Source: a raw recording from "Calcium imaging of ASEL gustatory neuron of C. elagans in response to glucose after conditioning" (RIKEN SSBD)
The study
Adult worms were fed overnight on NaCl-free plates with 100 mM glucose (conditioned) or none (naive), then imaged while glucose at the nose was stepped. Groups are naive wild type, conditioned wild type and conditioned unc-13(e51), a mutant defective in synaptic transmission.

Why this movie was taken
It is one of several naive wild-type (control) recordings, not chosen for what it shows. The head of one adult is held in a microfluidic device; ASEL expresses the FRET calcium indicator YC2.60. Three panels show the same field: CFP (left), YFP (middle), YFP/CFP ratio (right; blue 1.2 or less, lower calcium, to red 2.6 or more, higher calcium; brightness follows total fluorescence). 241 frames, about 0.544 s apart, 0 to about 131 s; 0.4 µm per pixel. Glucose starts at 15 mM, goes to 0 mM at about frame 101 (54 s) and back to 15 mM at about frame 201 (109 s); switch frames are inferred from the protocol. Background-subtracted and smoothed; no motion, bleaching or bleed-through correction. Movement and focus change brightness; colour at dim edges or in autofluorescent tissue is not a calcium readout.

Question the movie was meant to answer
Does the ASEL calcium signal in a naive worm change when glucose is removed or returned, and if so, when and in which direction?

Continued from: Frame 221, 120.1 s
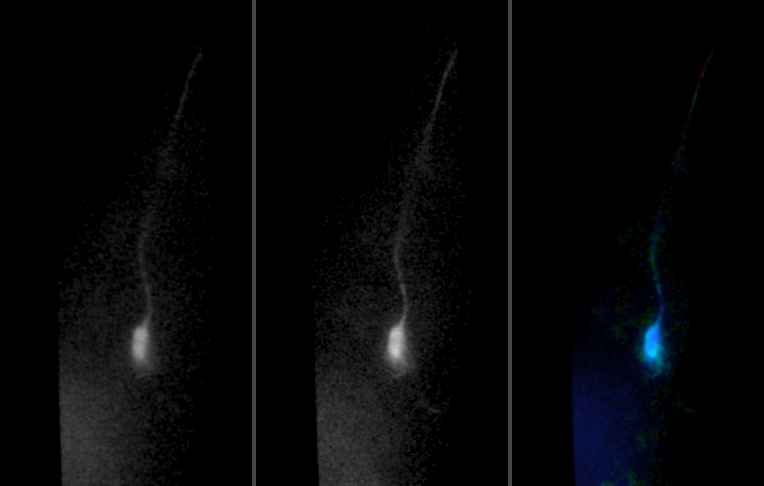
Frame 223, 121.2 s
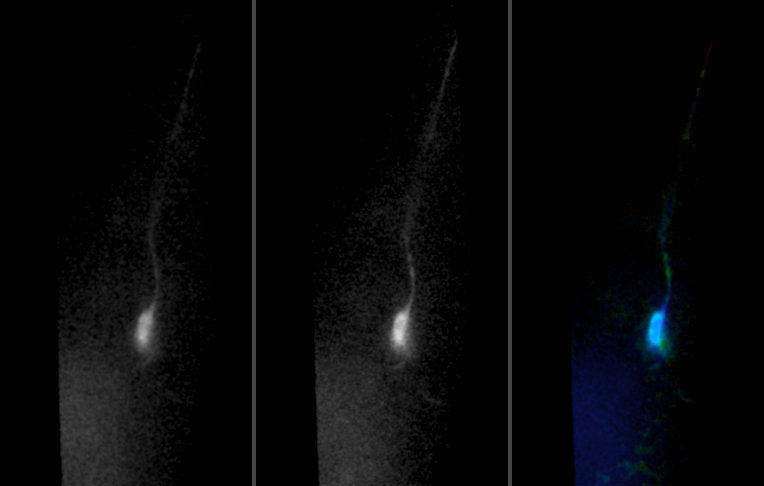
The worm keeps pushing its head tissue back toward the nose, and ASEL rides along with its calcium still low about 12 s after glucose returned. The soma advances about 2 µm and then, after 120.6 s, nearly 4 µm in the next half second, tilting slightly. The proximal dendrite shifts forward and sideways with it. The continued, faster advance after the sharp bend had opened suggests a fresh forward push by body-wall muscle rather than passive recoil alone, though the frames cannot separate the two.

The soma's core ratio stays low and looks a little more even, so the slightly lower front at 120.1 s was probably a movement effect. Higher-ratio patches appear along the proximal dendrite and one rear soma margin, but CFP and YFP brighten together, as a focus change would produce, so imperfect channel overlap is likelier than local calcium entry. Clearance and entry are probably near balance at this lower level, with no sign yet of recovery in 15 mM glucose.

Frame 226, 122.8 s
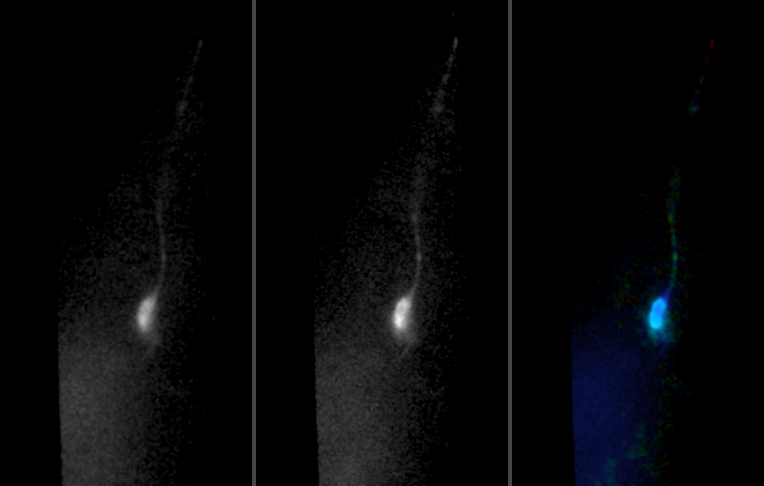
The worm carries on its forward push, but it is slowing, and ASEL keeps its calcium low about 13 to 14 s after glucose returned. The soma takes its largest step toward the nose by 121.7 s and smaller ones after that, about 6 µm in all, while a swelling on the distal dendrite comes forward too and the middle of the dendrite fades. As in the earlier thrusts, body-wall muscle is probably moving the head along the channel, with part of the dendrite tilting out of focus. The slowing would fit the contraction nearing its limit or the confined tissue resisting it.

The soma's core ratio stays low throughout, although CFP and YFP both brighten by about a tenth as the soma comes into better focus, so the reading does not depend on focus. The higher-ratio patch at the soma's rear margin mostly fades as the movement slows, which supports imperfect channel overlap as its cause. ASEL still shows no recovery, so calcium entry probably remains reduced in 15 mM glucose.

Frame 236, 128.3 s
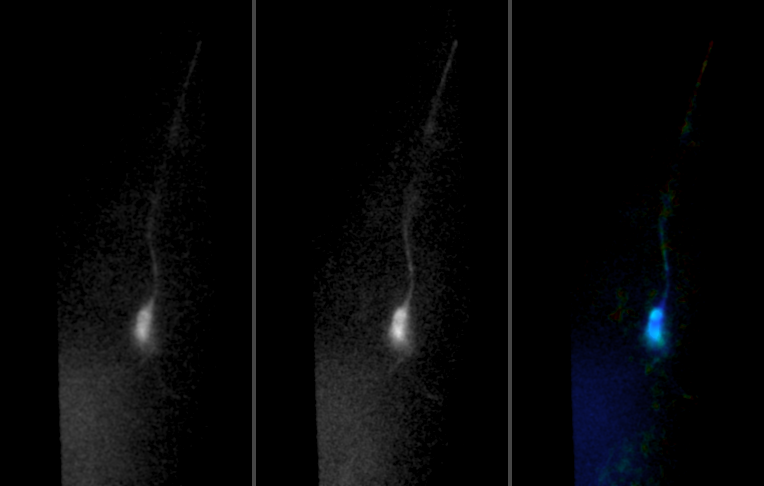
ASEL keeps its calcium low to about 19 s after glucose returned, and may let it slip slightly further. The soma's core ratio shows no recovery, easing from about 1.48 to 1.43, and from about 125.5 s a lower-ratio patch appears within it, clearest at 128.3 s. The proximal dendrite also looks lower than at 122.8 s. Soma YFP and CFP dim together as the head withdraws, so a focus change or imperfect channel overlap could produce so small a shift, as could slow YFP bleaching. Calcium entry probably remains reduced while glucose is present, with clearance balancing or slightly exceeding it. Unlike the removal response, which had largely faded from its peak by a similar delay, this low state has not visibly rebounded.

The worm meanwhile eases out of its forward push. The soma drifts back about 4 µm, mainly between 124.4 and 127.2 s, and then nearly stops, while the proximal dendrite bows. This slow retreat probably reflects relaxing body-wall muscle, and as the ratio was already low before it began, it does not explain the low calcium.

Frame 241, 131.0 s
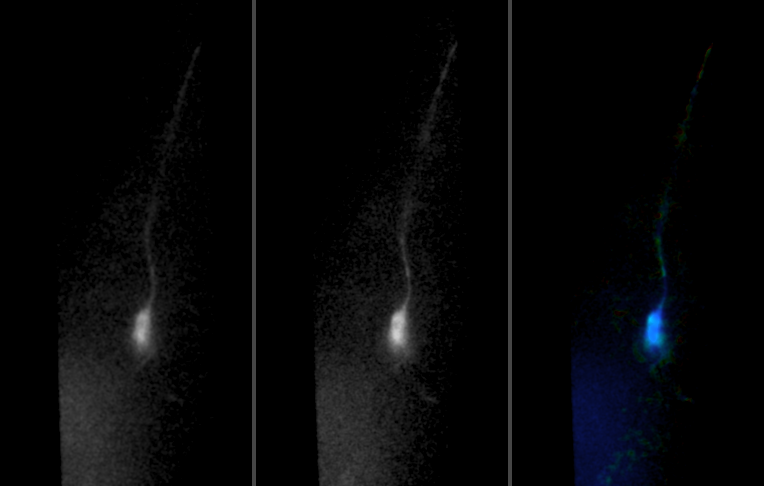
ASEL ends the recording with its calcium still low about 22 s after glucose returned, so no recovery is seen before the movie stops. The lower-ratio patch noted at 128.3 s spreads through more of the soma's core by 131.0 s, where the ratio is about 1.38, the lowest of the movie. This slight further easing comes with only a small backward drift of the soma. CFP and YFP show no clear opposite change, and the dim proximal dendrite shows only patchy flicker. Reduced calcium entry with continued clearance probably explains the low state, but slow YFP bleaching or focus could produce the last small decline.

Across the movie, this naive ASEL raises calcium strongly but mostly transiently on glucose removal, holds a modestly raised level while glucose is absent, and lowers it on return, as an OFF cell would. The removal response stands well above the spontaneous wandering; the fall is less secure because it is smaller and was tested once. Whether ASEL senses glucose itself or receives the signal from other neurons remains open, as does a flow or osmotic contribution.

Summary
ASEL samples fluid at the nose through its ciliated dendrite and turns depolarization into calcium entry, which YC2.60 reports as a higher YFP/CFP ratio. The nose and cilium lie outside the imaged field. In steady 15 mM glucose the soma ratio wandered between about 1.5 and 1.9: a fall to 13 s, brief rises near 19.6 and 28 s, and a step up at 34 s that mostly cleared by 48 s before a small rebound. After glucose removal at about 54 s it jumped from 1.6 at 54.6 s to 2.2 at 55.7 s and about 2.7 by 58 s, with CFP falling as YFP rose; the proximal dendrite appeared to lead. It fell from about 60 s while glucose was still absent, probably through reduced entry and continued clearance, and settled from about 79 s at about 1.86, still above the level before removal. After glucose returned at about 109 s, it fell to about 1.5 by 115 s and stayed low, reaching 1.38 at 131 s. The head repeatedly slid and bent in the channel, probably through body-wall muscle.

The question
Yes: this naive ASEL raised calcium on glucose removal and lowered it on return, as an OFF cell would. The rise is clear: it began about half a second to a second after the nominal switch and was about three times the range of the spontaneous wandering. Three other naive recordings begin to rise at the same frame. The fall, about 0.3, is less secure. It began about a second after the nominal switch, persisted through movement in both directions, and is too quick for bleaching, but it is no larger than the earlier wandering. The other three naive worms also end lower after return, although in two of them a decline had begun beforehand. The movie answers the question clearly for removal and probably for return. It cannot establish direct glucose sensing or exclude flow or osmotic effects, and its switch times are inferred.

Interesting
1. ASEL's calcium rose and recovered in constant glucose (17 to 23 s, 34 to 48 s). At both rises CFP dimmed while YFP held or brightened, and the step at 34 s came with the head nearly still, so I am fairly sure these are real; two other naive worms show larger swings. This could be intrinsic activity or input from other neurons. Long recordings in constant glucose with a calcium-insensitive reference, in naive wild type and naive unc-13, would test it.

2. The removal peak decayed to a plateau about 0.25 above the level just before removal, which lasted until glucose returned; the low state after return showed no rebound for 22 s and ended below the earlier level in the same 15 mM glucose. This could mean a transient plus a tonic OFF component. I am moderately sure of the plateau, since YFP bleaching would hide rather than create it, but unsure of the final undershoot, which bleaching could produce. Longer, repeated steps with no-step bleaching controls would help.

3. At 55.1 s the proximal dendrite had covered well over half of its rise and the soma about a quarter, as expected if the signal starts at the sensory ending. I am moderately unsure, because the dendrite is dim and thin and only one of the other naive worms shows a similar lead. A glucose-conditioned unc-13 worm also rises at the switch, which suggests that release through UNC-13 is not required, at least after conditioning. Faster imaging of cilium, dendrite and soma in naive unc-13 would test whether ASEL senses glucose itself.

